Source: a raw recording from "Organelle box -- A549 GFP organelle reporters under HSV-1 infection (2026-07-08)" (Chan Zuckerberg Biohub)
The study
Live A549 human lung adenocarcinoma cells, each well carrying one GFP-tagged organelle marker, were left uninfected or infected with mCherry-tagged herpes simplex virus 1 (HSV-1) at MOI 3 and imaged on a spinning-disk confocal. With this marker there are 32 infected fields (wells B3, C3) and 18 uninfected fields (wells A3, D3).

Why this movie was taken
It is one infected field, well C3, from a collection pairing organelle reporters with label-free phase, virus and nuclear signals. Nobody chose it for what it shows. Top left: GFP-tagged TOMM70, mitochondrial outer membrane, as a maximum projection that may not span the whole cell depth. Top right: phase reconstructed from brightfield, one plane. Bottom left: the virus's mCherry, which fills infected cells, one plane. Bottom right: Hoechst (DNA), one plane. Seven frames, at 0, 3, 6, 9, 12, 15 and 18 h after virus was added; 0.351 µm per pixel. Fluorescence is shown with gamma 0.7 and fixed contrast, and the brightest parts can saturate. Bleaching, drift and focus are uncorrected. Cells can move, divide or detach unseen between frames.

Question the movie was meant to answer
What, if anything, happens to the mitochondrial marker, cell shape, nuclei and viral signal over 18 h after virus is added, and when?

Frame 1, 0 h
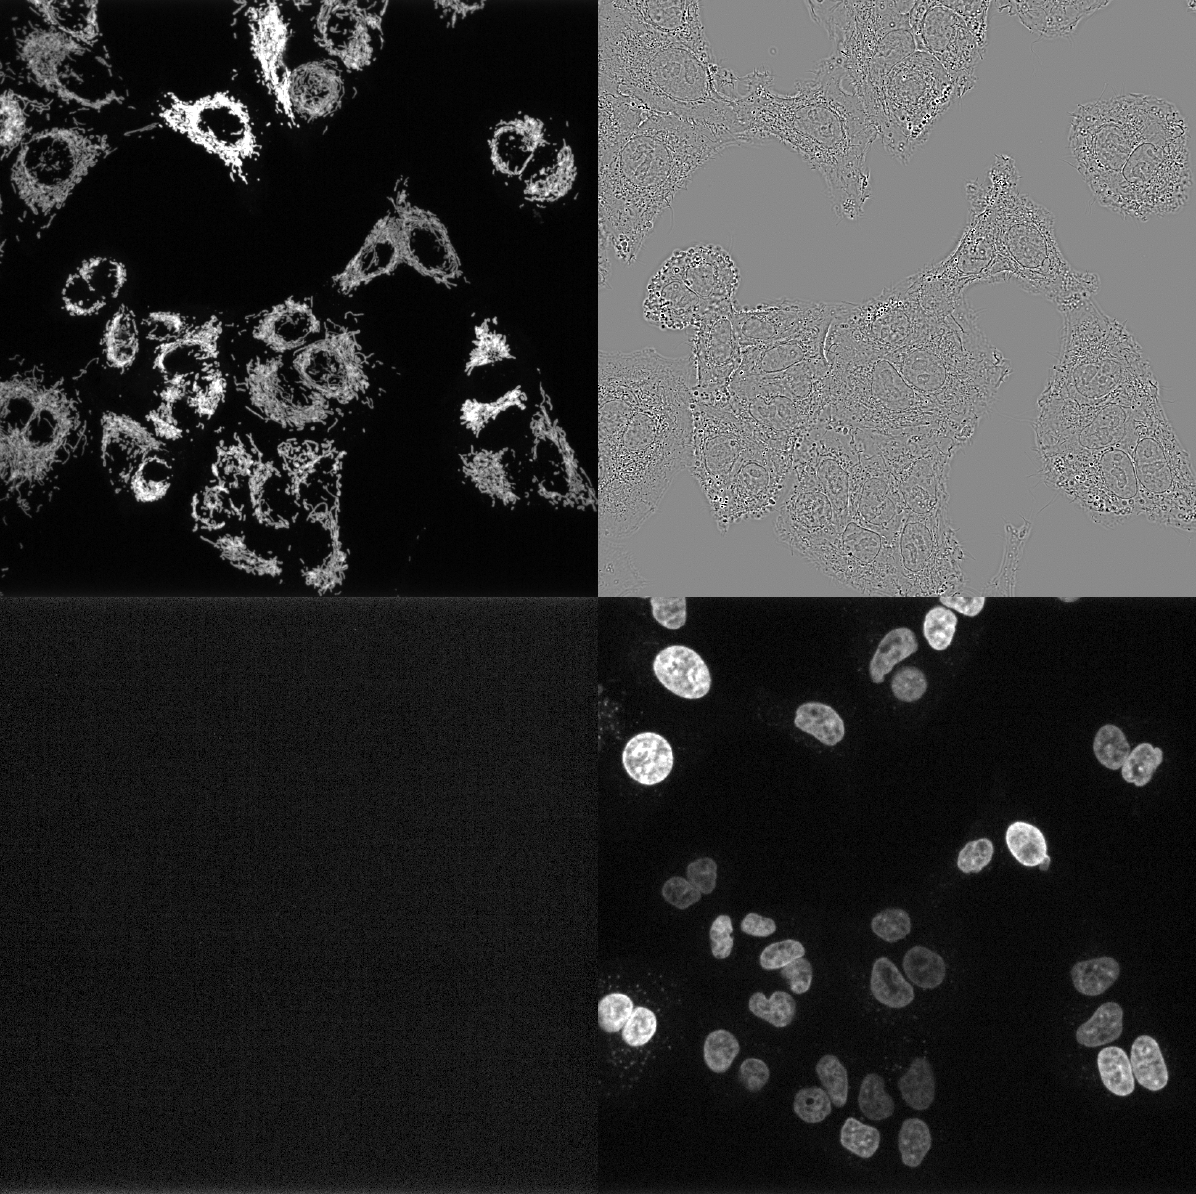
These A549 cells are lung adenocarcinoma epithelial cells that spread flat and grow in islands. Their mitochondria form a dynamic network, shaped by fusion, fission and transport along microtubules. TOMM70 sits in the outer membrane, where it receives precursor proteins and their chaperones for import, so its GFP tag outlines each mitochondrion without reporting respiration or membrane potential. HSV-1 is known to deliver its DNA through nuclear pores, then express genes and replicate in the nucleus, enlarging replication compartments that push host chromatin aside. The experiment asks when that takeover reaches mitochondria, nuclei and cell shape.

The cells are now at their pre-expression baseline. No mCherry rises above background, as expected before viral genes make detectable protein; this cannot show whether virions have already bound or entered. Mitochondria run as threads around most nuclei and toward the cell edges, though some cells hold denser or more clumped networks, and TOMM70 brightness varies several-fold, probably reflecting uneven reporter expression and cell thickness. Nuclei are mostly smooth ovals, a few lobed, with textured interphase chromatin and no clear mitotic figures. Most cells are spread and in contact, but one rounded, granular pair at an island's edge shows that rounding alone will not prove infection.

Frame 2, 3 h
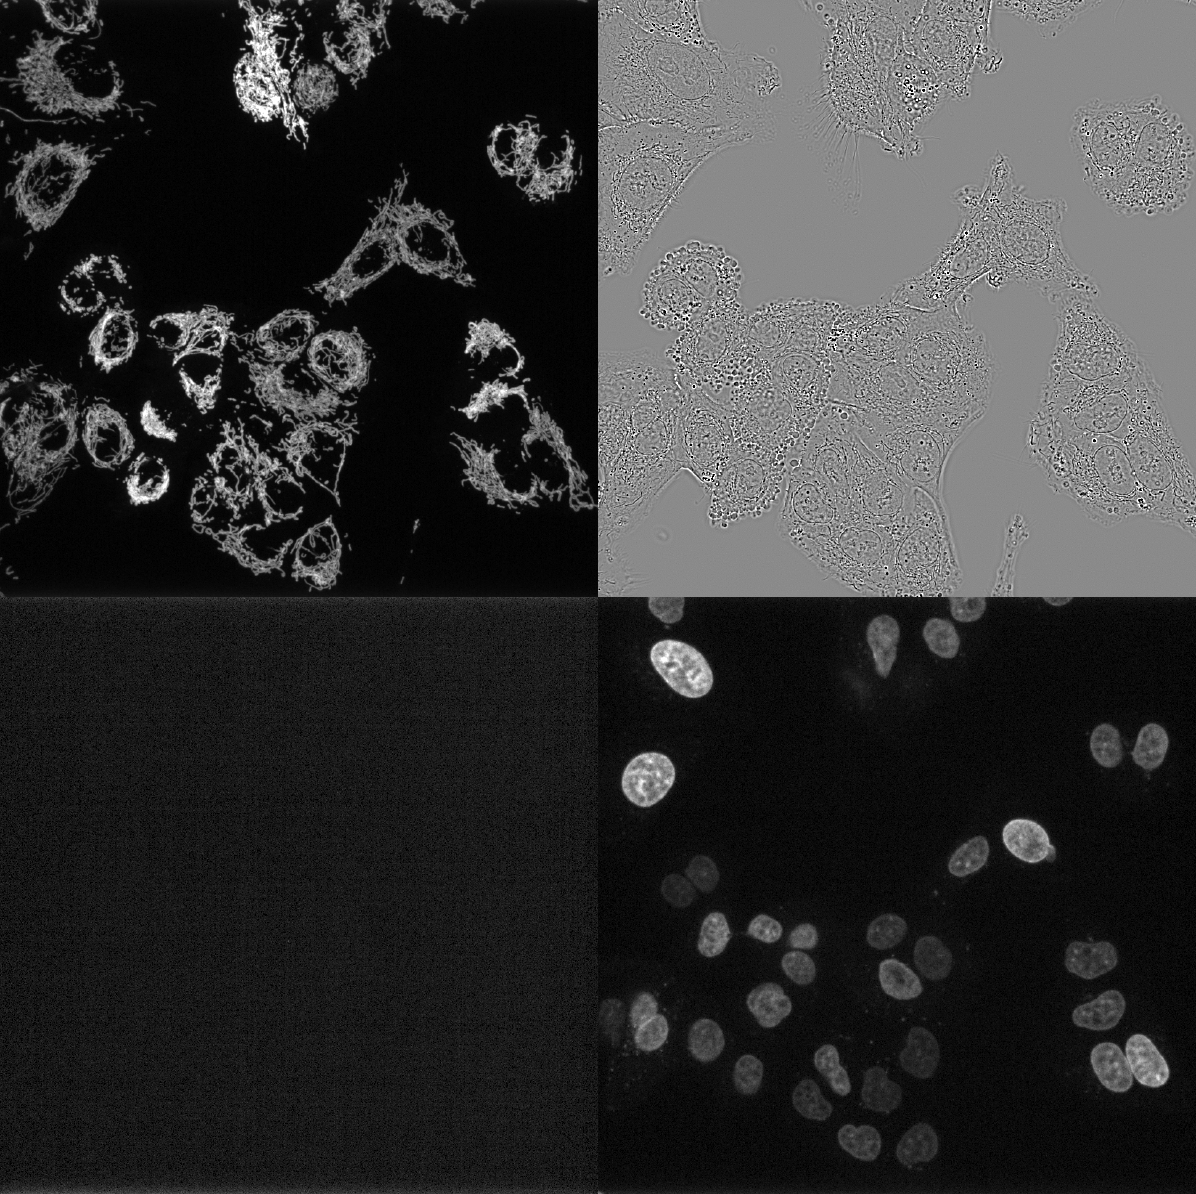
The cells are still in the window before detectable viral protein: mCherry stays at background. In HSV-1 infections generally, genomes can be in nuclei with early genes active by 3 h, so infection may be under way unseen, and the reporter must also be made and mature.

Mitochondria change first. In the central and lower island, short, crowded pieces at 0 h give way to longer, separate, curving threads, and some cells extend looser networks around their nuclei. Fusion outpacing fission would do this. Uninfected fields in other wells show no such lengthening over the same interval, while two other infected fields do, so an early response to the inoculum or virus is more likely than handling alone. Less crowding may still exaggerate it. The rounded pair keeps short fragments, so the change is not universal.

Cells remain motile: the brightly TOMM70-labelled cell between the upper islands has apparently joined the top one, where fine retraction fibres now trail from the edge. Granular, bleb-like margins have spread in the central island, possibly mild stress. Nuclei retain textured chromatin, without clear replication compartments; Hoechst also dims, less strongly, in uninfected fields, so bleaching explains part of its fall.

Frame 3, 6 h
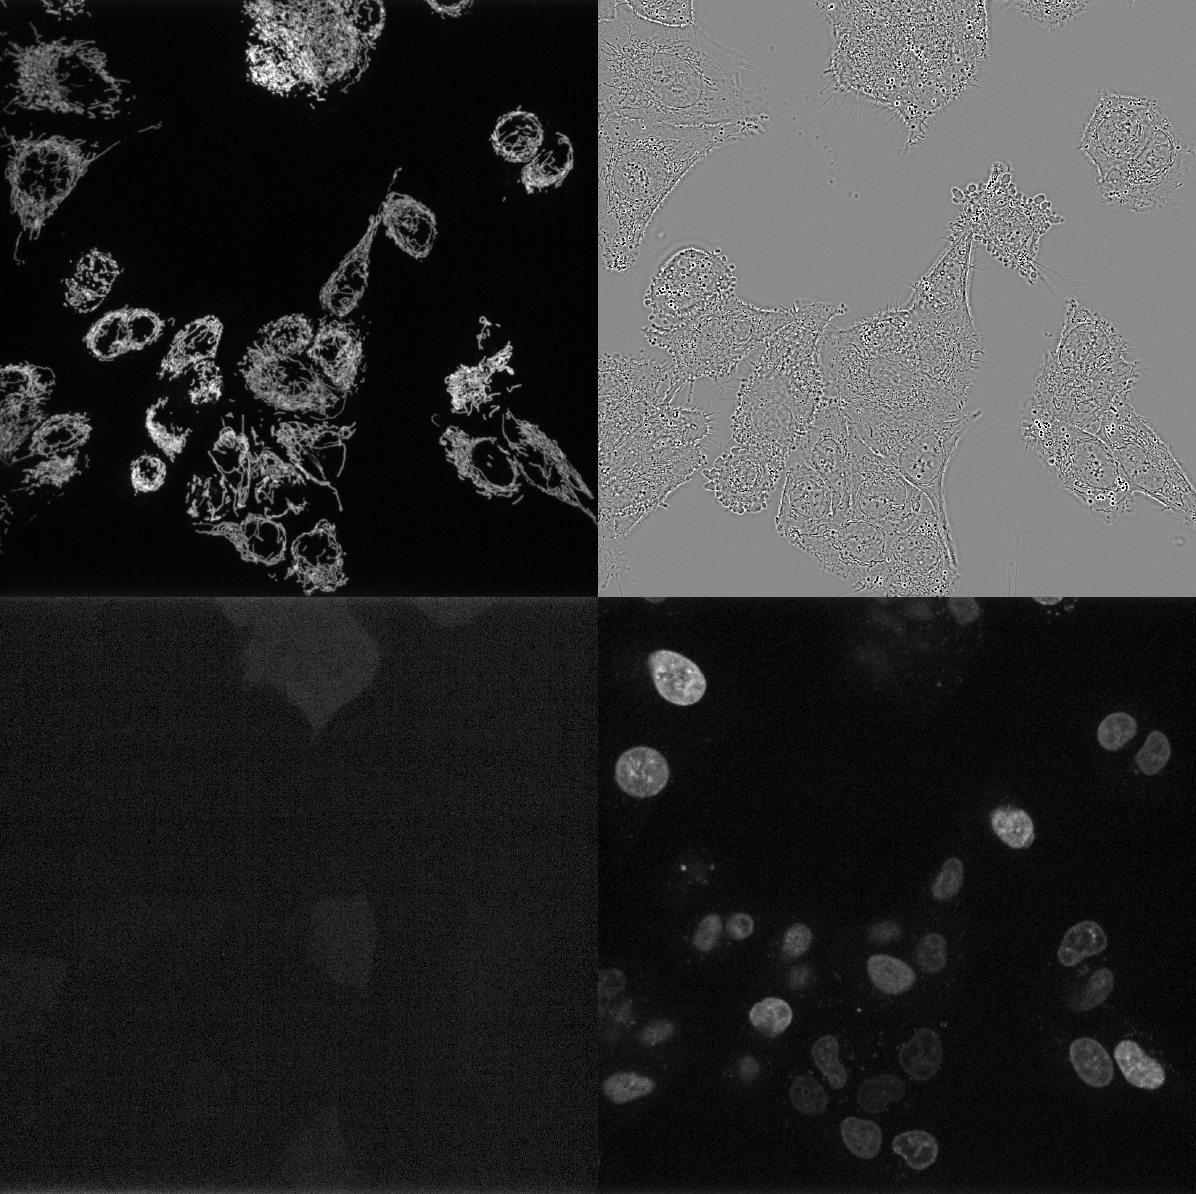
Viral gene expression has now crossed the detection threshold in a minority of cells. Faint mCherry fills the compact top island and a cell beside it at the field's edge, a cell in the central island and one at the lower edge, with fainter signal at the left and a trace in the right island. The patchy start probably reflects differences in genome dose and timing of entry; dark cells may still be infected.

Mitochondria show no single infection response yet. In the top island they are densely crowded, and its nuclei have blurred, suggesting the cells have thickened or piled up. The mCherry-positive central cell has shorter, crowded pieces, yet dark cells also vary: the rounded pair's mitochondria are more fragmented, while lower-island cells keep long threads.

The lower mCherry-positive cell's nucleus has rim-enriched chromatin, possibly an early replication compartment. The uppermost right-island nucleus looks similar although its cell's mCherry is barely above background, so chromatin can be displaced while the reporter is only just detectable.

Blebbing is reversible and not tied to mCherry: the upper-right pair has smoothed, while one dark cell has contracted and blebbed, still tethered to its neighbour.

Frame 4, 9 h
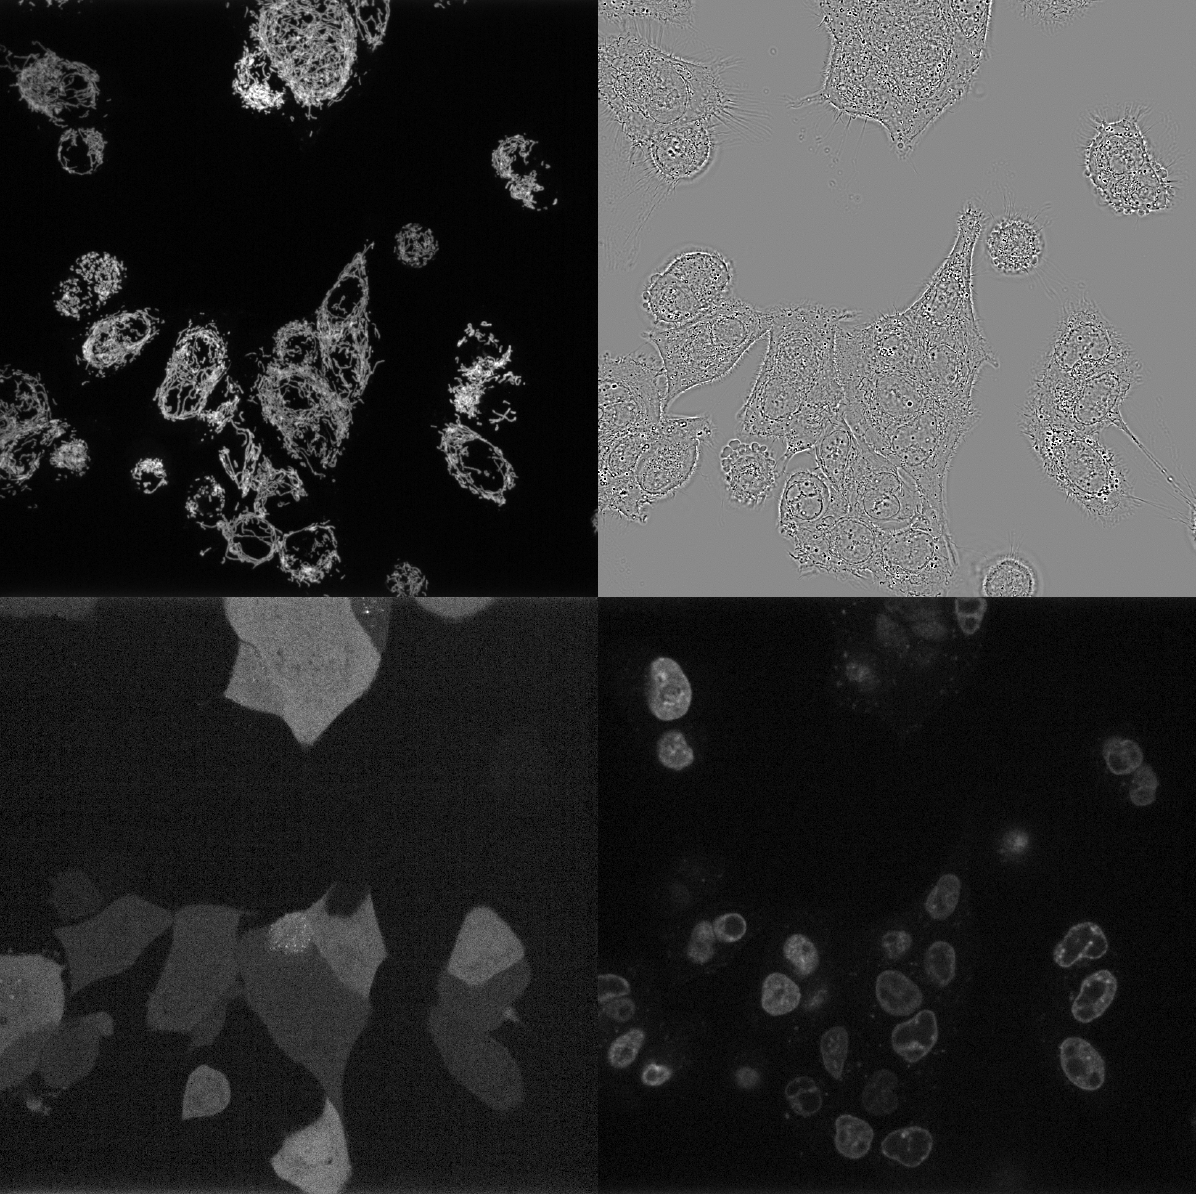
Viral expression has spread from a few cells to most of the islands, and its strength differs between cells. mCherry is brightest in the cells that led at 6 h, while sharp steps in brightness at cell borders suggest most neighbours still have separate cytoplasm.

Nuclei now show the takeover more clearly: rim-enriched chromatin around darker interiors has spread to all three right-island nuclei and several at the left, consistent with growing replication compartments. The right-island cell that looked this way with only a trace of mCherry at 6 h is now strongly positive, so its chromatin changed while reporter was just emerging. The upper-right pair, barely above background, shows similar rims.

Mitochondria do not collapse uniformly. Threads persist as perinuclear cages in positive central and top-island cells, while the brightest right-island cell holds clumps.

Cells are losing spread area: they now cover about 49% of the field, against 60% at the start, while uninfected fields fill in. Part of this is departure, since the right island's fourth cell has moved out of view, leaving a long tether. The blebbed cell has rounded and separated, and an upper-left cell has retracted, leaving long fibres. Both are still mCherry-dark, so withdrawal does not simply follow reporter level.

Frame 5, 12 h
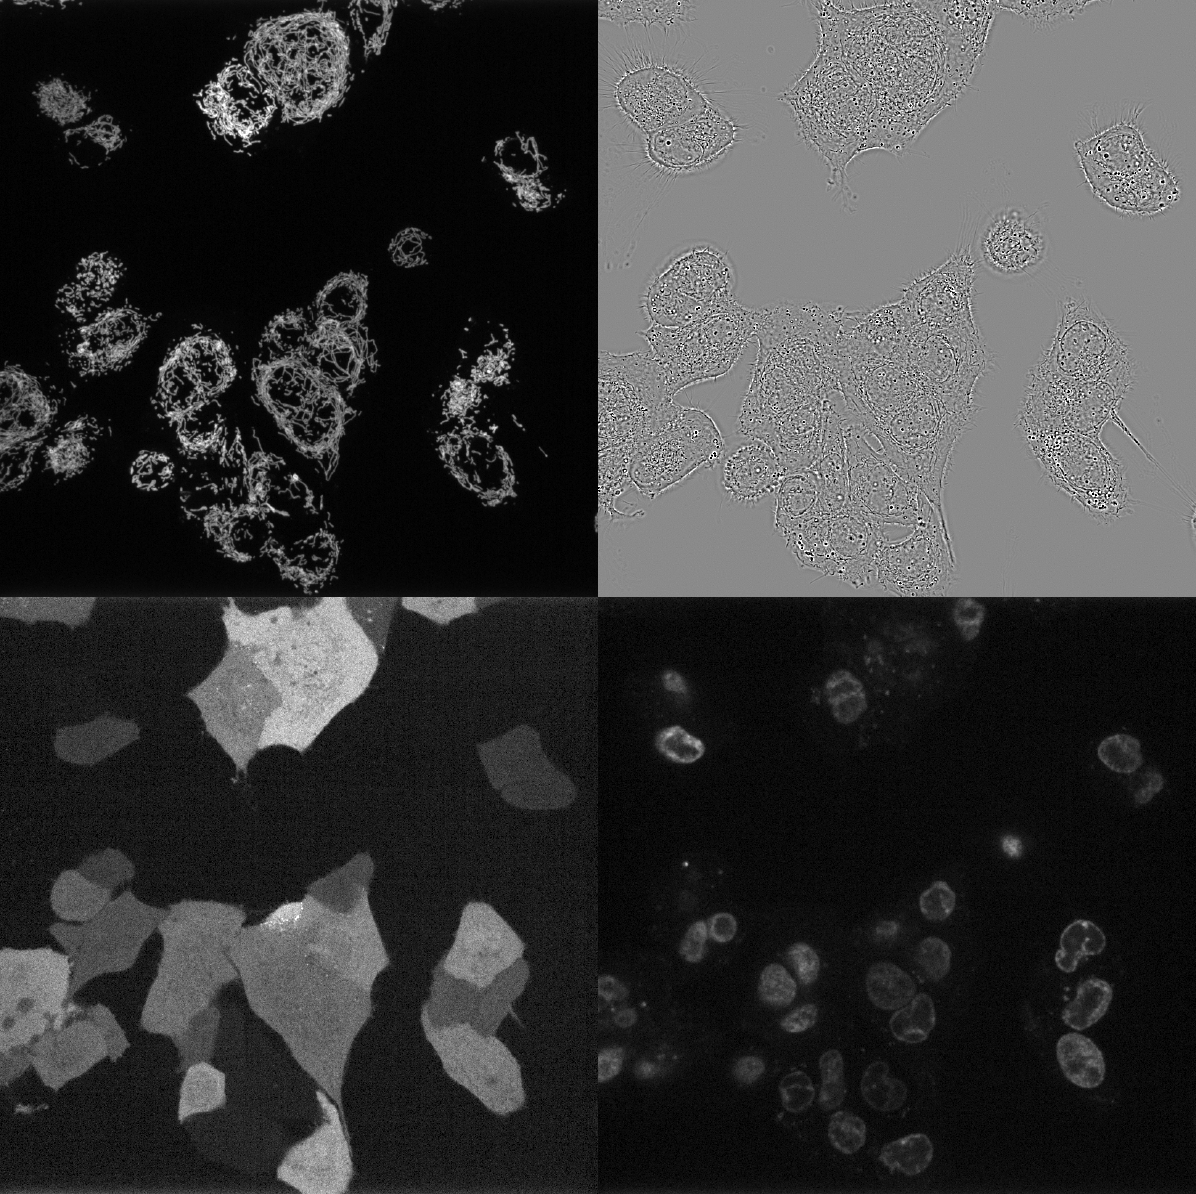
Viral expression is now broad and still rising: mCherry has strengthened in most positive cells and newly fills the upper-right pair and the lower cell of the upper-left pair, while that cell's partner stays almost dark. The upper-right nuclei showed chromatin rims when signal was barely above background, again suggesting that nuclear change begins before the reporter is strong. The lower upper-left cell's retraction also came first, so its darkness at 9 h was weak evidence that its shape change was unrelated to infection.

Mitochondria are shortening in many cells. Threads give way to short rods in the lower island and the lowest right-island cell, probably through more fission or less fusion. Uninfected fields show no such step. Yet several lower-island cells remain nearly mCherry-dark, while strongly positive top- and central-island cells keep long perinuclear threads, so reporter level does not predict fragmentation.

Several nuclei keep chromatin rims, and the uppermost right-island nucleus is markedly indented. Most cells stay spread, and the contracted mCherry-positive cell beside the lower island has flattened again. The isolated round cell remains dark with compact, bright DNA, possibly dying, though it may be out of focus.

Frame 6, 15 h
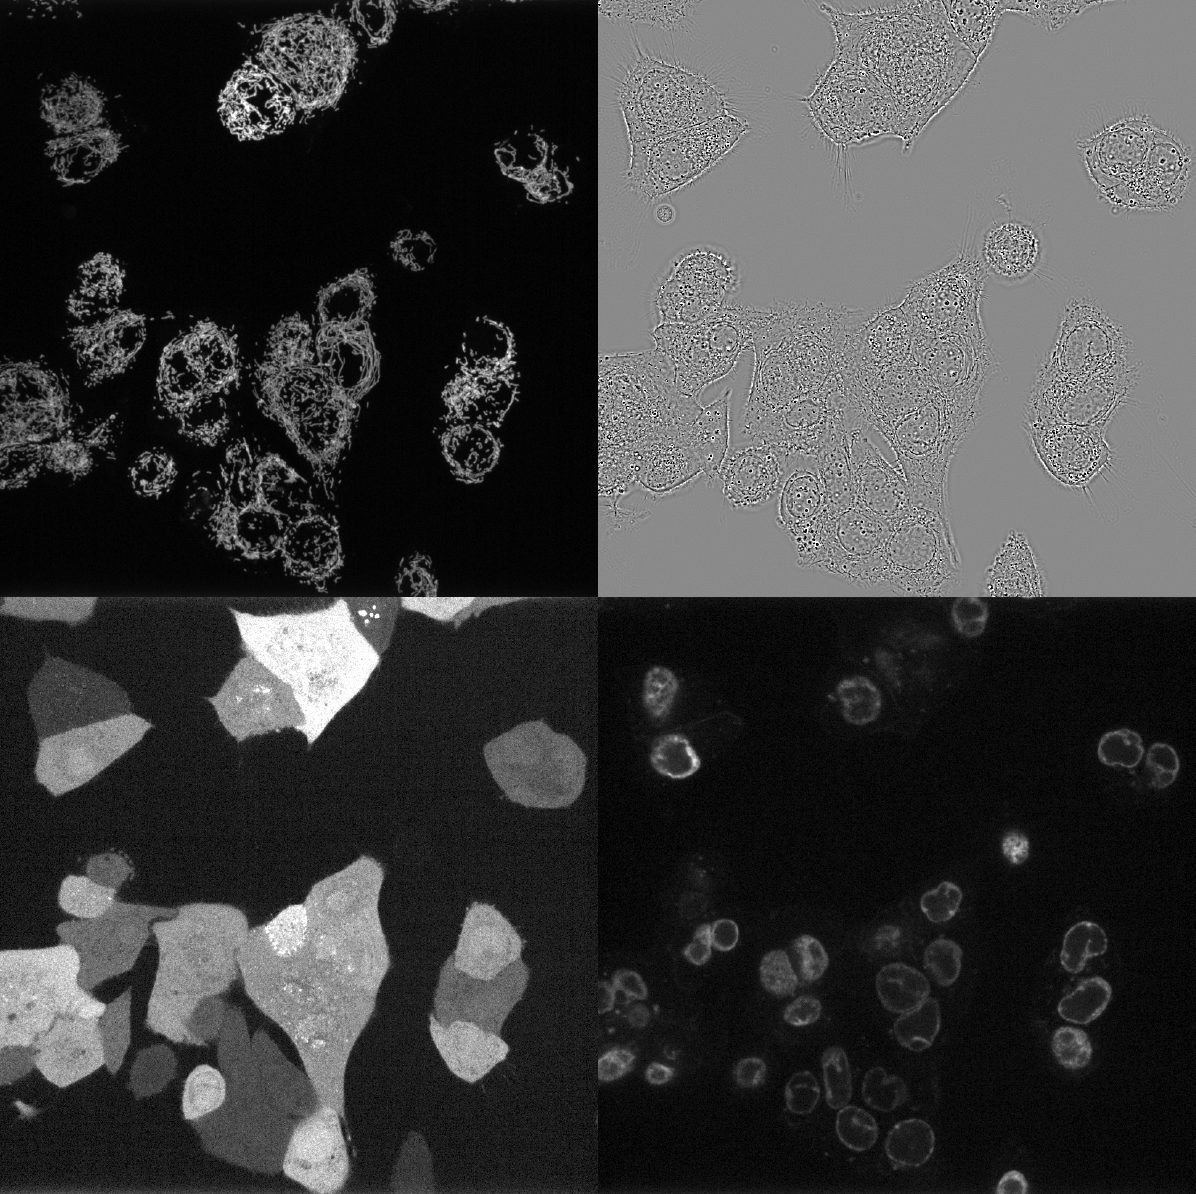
Infected neighbours in the central island may have fused, but this is unproven. At 12 h its upper cell was clearly dimmer than the cells below; now mCherry is nearly even across several nuclei and the sharp upper border has gone, as expected if cytoplasm mixed. HSV-1 entry glycoproteins on infected-cell surfaces can cause such fusion. Converging expression is just as plausible: the late-starting lower cell of the upper-left pair, which keeps a sharp border, brightened about as much in the same 3 h, and a faint step remains at the central island's outer edge. A bright, speckled cell also keeps a sharp outline there.

Viral expression still rises, now clearly including the lower island and the upper cell at the upper left. mCherry puncta cluster near nuclei in the central and top islands, possibly assembly sites or degradative vesicles. Chromatin has thinned to rims around darker interiors in more nuclei, including both upper-right ones, consistent with expanding replication compartments.

Mitochondria gather around nuclei in the lower island, where pieces are shorter than at 12 h; the central island still holds long threads. The upper-left pair has respread, while the lowest right-island cell has contracted. The isolated round cell stays essentially mCherry-dark with DNA still compact, about a third of its early area, so it may still be dying.

